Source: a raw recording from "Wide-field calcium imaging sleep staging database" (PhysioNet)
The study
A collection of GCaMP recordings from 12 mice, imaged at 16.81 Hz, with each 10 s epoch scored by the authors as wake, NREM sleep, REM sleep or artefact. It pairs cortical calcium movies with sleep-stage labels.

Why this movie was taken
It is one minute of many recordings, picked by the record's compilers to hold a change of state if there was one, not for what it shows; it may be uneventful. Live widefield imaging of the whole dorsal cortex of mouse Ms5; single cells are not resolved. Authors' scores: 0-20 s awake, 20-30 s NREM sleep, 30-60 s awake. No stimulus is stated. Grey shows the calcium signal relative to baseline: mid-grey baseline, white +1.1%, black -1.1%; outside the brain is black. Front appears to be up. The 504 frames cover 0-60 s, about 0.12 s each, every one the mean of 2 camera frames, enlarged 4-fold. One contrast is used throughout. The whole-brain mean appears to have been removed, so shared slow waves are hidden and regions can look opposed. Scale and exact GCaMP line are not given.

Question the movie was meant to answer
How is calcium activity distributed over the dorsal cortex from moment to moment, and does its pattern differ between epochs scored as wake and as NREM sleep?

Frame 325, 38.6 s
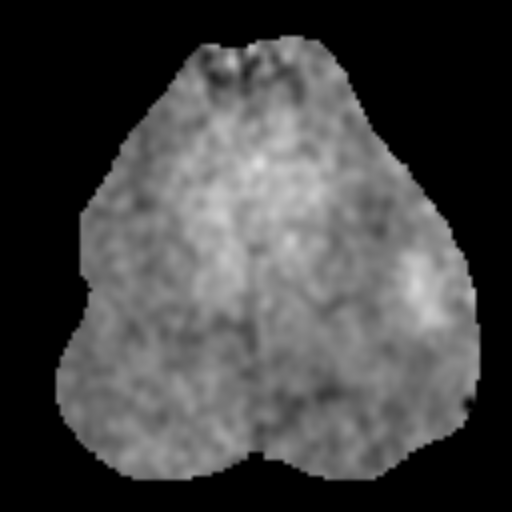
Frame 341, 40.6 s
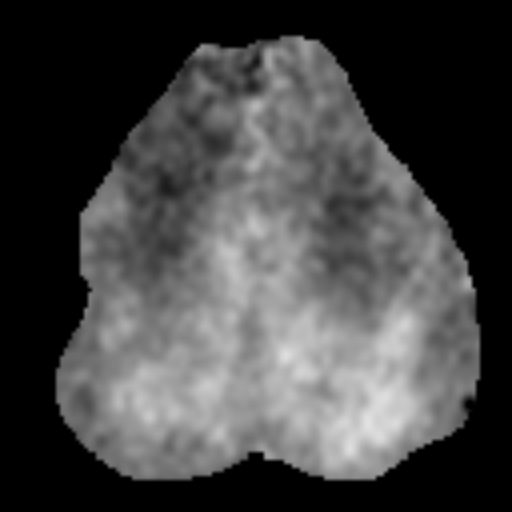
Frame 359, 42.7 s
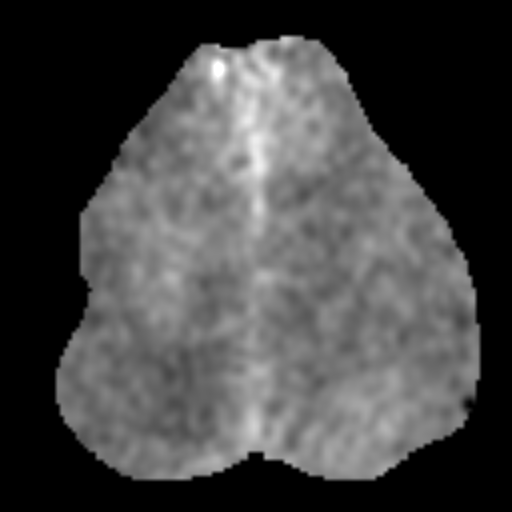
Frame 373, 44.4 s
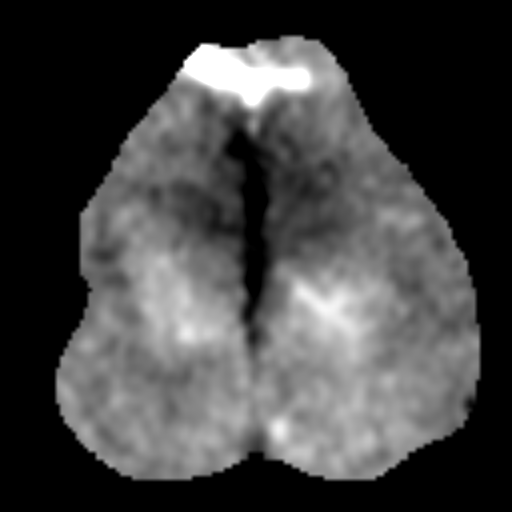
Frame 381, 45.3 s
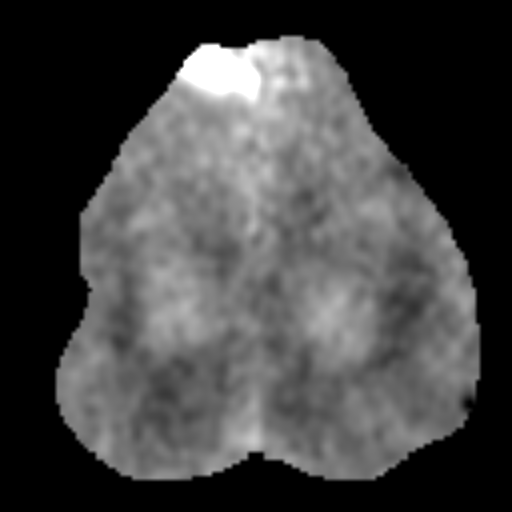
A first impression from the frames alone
A possible brief drowsy episode inside wake, ended by an abrupt arousal-like event. Seen: in awake-scored time visual and medial cortex take the lead at 40.6 s, with sensorimotor lows returning at about 41.2 and 42.1 s. The sinus is then bright along most of its length as areas level out at 42.7 s, and within 1 s the strongest paired burst and midline disturbance begin (43.5-44.4 s). The NREM-scored epoch also shows a posterior lead in repeated pulses (about 25.6, 26.6, 27.7 s), and its sinus is bright along its length as that lead weakens at 29.1 s. Inference: the two episodes may share one short sequence, with the wake one a lapse too brief for 10 s scoring, followed by a movement or arousal. Two examples are few, and the first ends without a comparable burst.

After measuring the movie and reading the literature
Brief sleep-like cortical pattern during scored wakefulness
For about two seconds scored as awake, one mouse's cortex looked much as it had in a scored sleep epoch some 15 s earlier, and a strong burst followed, but similar patterns occur in other scored wake and the full sequence was seen once, so a lapse into drowsiness is possible and not shown.

The tests that would decide this, EEG, EMG, pupil and video at 40-45 s, cannot be run; none accompanies the movie. The test that could be run on the proposed shared sequence came out against it: posterior lead, sinus brightening and burst occur together after 1 of 22 posterior leads in six movies, and after neither lead in the main movie's NREM epoch.

What is seen is one clear event. With the whole-brain mean removed, only differences between areas remain. The front usually leads in this minute's wake and the back in its NREM-scored epoch. At 40.3 s, in scored wake, visual and medial cortex take the lead within about a quarter of a second, pulse for two seconds and level out. About one second later comes the largest of four paired parieto-medial bursts, and the midline turns dark. Frame repeats and seams do not explain it. The sinus brightening at 42.7 s is weak.

The resemblance to sleep is real inside the movie. The map correlates 0.94 with the NREM-minus-wake map, against at most 0.78 for 79 other wake windows; with the first wake component removed it is 0.58 against a wake 95th percentile of 0.29, but with five removed it no longer stands out (0.59 against 0.61). Local fluctuation equals the NREM level. A fine-edge test gives no sign that the brain image moved at the start, which weakens a movement explanation for the lead but not for the burst.

It does not carry to other recordings as a sleep marker. Ten posterior leads begin in scored wake in four of five other movies. In the same mouse, Ms5_fc8 matches the main NREM map in wake and not in its scored NREM, and its fluctuation is not raised in NREM. The sinus follows the lead by 1.3-1.8 s in this movie and Ms3_fc7 but not in Ms5_fc8 or Ms5_fc6; a delayed vascular residue is one reading (inference).

Mean removal can make the halves look opposed, so whether the back rose or the front fell is unknown.

Wang et al. (PMC9653484), the nearest paper opened, already report occipital patterns in drowsy wake and before microarousals. At most, one unverified wake event is left as new. A brief awake shift is favoured (60%), a drowsy lapse remains open (30%), and an artefact is less likely (10%). Cause and arousal state are untested.

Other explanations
1. A drowsy lapse of about 2 s ended by arousal, about 30%. FOR: map match 0.94 (1 event); after removing the first wake component 0.58, against wake 95th percentile 0.29 and maximum 0.62. Local 0.5-3.9 Hz fluctuation 0.115, like NREM 0.114; other wake epochs 0.070-0.087. No sign of image movement at onset. Wang et al. report occipital patterns in drowsy wake. AGAINST: template is one 10 s epoch; it does not pick out scored NREM in the same mouse; after five wake components the match (0.59) is below the wake 95th percentile (0.61); fluctuation is as high in the burst (0.113) and not raised in Ms5_fc8 NREM (0.048-0.052); the NREM epoch does not show the same sequence (0 of 2 leads).
2. Movement already at 40.3 s: a sub-case of the best explanation, about 15%. The large frame difference at 40.4 s is the pattern change itself and is no independent evidence; the fine-edge test is against it. At 43.5 s the frame is among the two largest fine-structure jumps, so movement is more credible for the burst.
3. Non-neural artefact (blood volume, movement, mean removal), about 10%. FOR: sinus, vessels and front vary strongly, and mean removal mirrors front and back. AGAINST: bilateral, area-shaped, repeated pulses.
4. Borderline or mis-scored 20-30 s epoch, so the template may not be NREM: untestable.

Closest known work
NEAREST: PMC9653484 (opened; Wang 2022, Nat Commun). Same: cortex-wide calcium imaging in mice with global signal removed; motor cortex more active in wake, visual/retrosplenial more in REM; NREM alternates between REM-like occipital and opposing patterns; such patterns in wake occur in drowsy states with constricted pupil and no facial movement (text citing Supplementary Fig. 15); more of them before microarousals (text citing Supplementary Fig. 17). Those figures may show similar events; I could not view them. Differs: their template is REM, with EEG/EMG and pupil. Left as new: one unverified wake event resembling an NREM-scored map and followed by a burst.
PMC7758068 (opened; Turner 2020, eLife). Head-fixed mice drift between wake and sleep and the classifier's awake class includes drowsy data; haemodynamics, no such sequence in the passages read.
PMC5883328 (opened). Running/arousal affects areas differently (limb motor depolarised, barrel hyperpolarised, V1 biphasic). Supports area contrasts in wake; limb-motor rise does not predict the frontal low here.
PMC13183868 (opened). Short NREM microarousals (<5 s) show lower M1 firing. Differs: electrodes, arousals from sleep.

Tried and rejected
Seams or repeated frames: rejected. Front-back index as a sleep marker: rejected, occurs in wake of 4 of 5 other movies and averages -0.46 and -0.34 in the two NREM epochs of Ms5_fc8. Local fluctuation as a sleep marker: raised in main and Ms3_fc7 NREM, not Ms5_fc8 NREM; mean removal hides shared slow waves, so this failure does not exclude sleep. Sinus brightness as a sequence marker: rejected, present in 70-86% of frames of both wake and NREM after 20 s in Ms5_fc8. Main NREM template in other movies: does not single out NREM. Shared sequence: not reproduced. Movement at 40.3 s from fine edges: not found. My earlier use of the 40.4 s frame difference as a movement sign is withdrawn. Limits: ROIs chosen after viewing and not registered across mice; Ms1 has a different field and edge bands; overlapping windows are not independent.
Processing: mean removal could turn a change in one half into an apparent opposite change in the other, so absolute rises and falls are not known. Averaging 2 frames could not create a 2 s event. One minute per recording was chosen for state changes, so rates cannot be generalised.

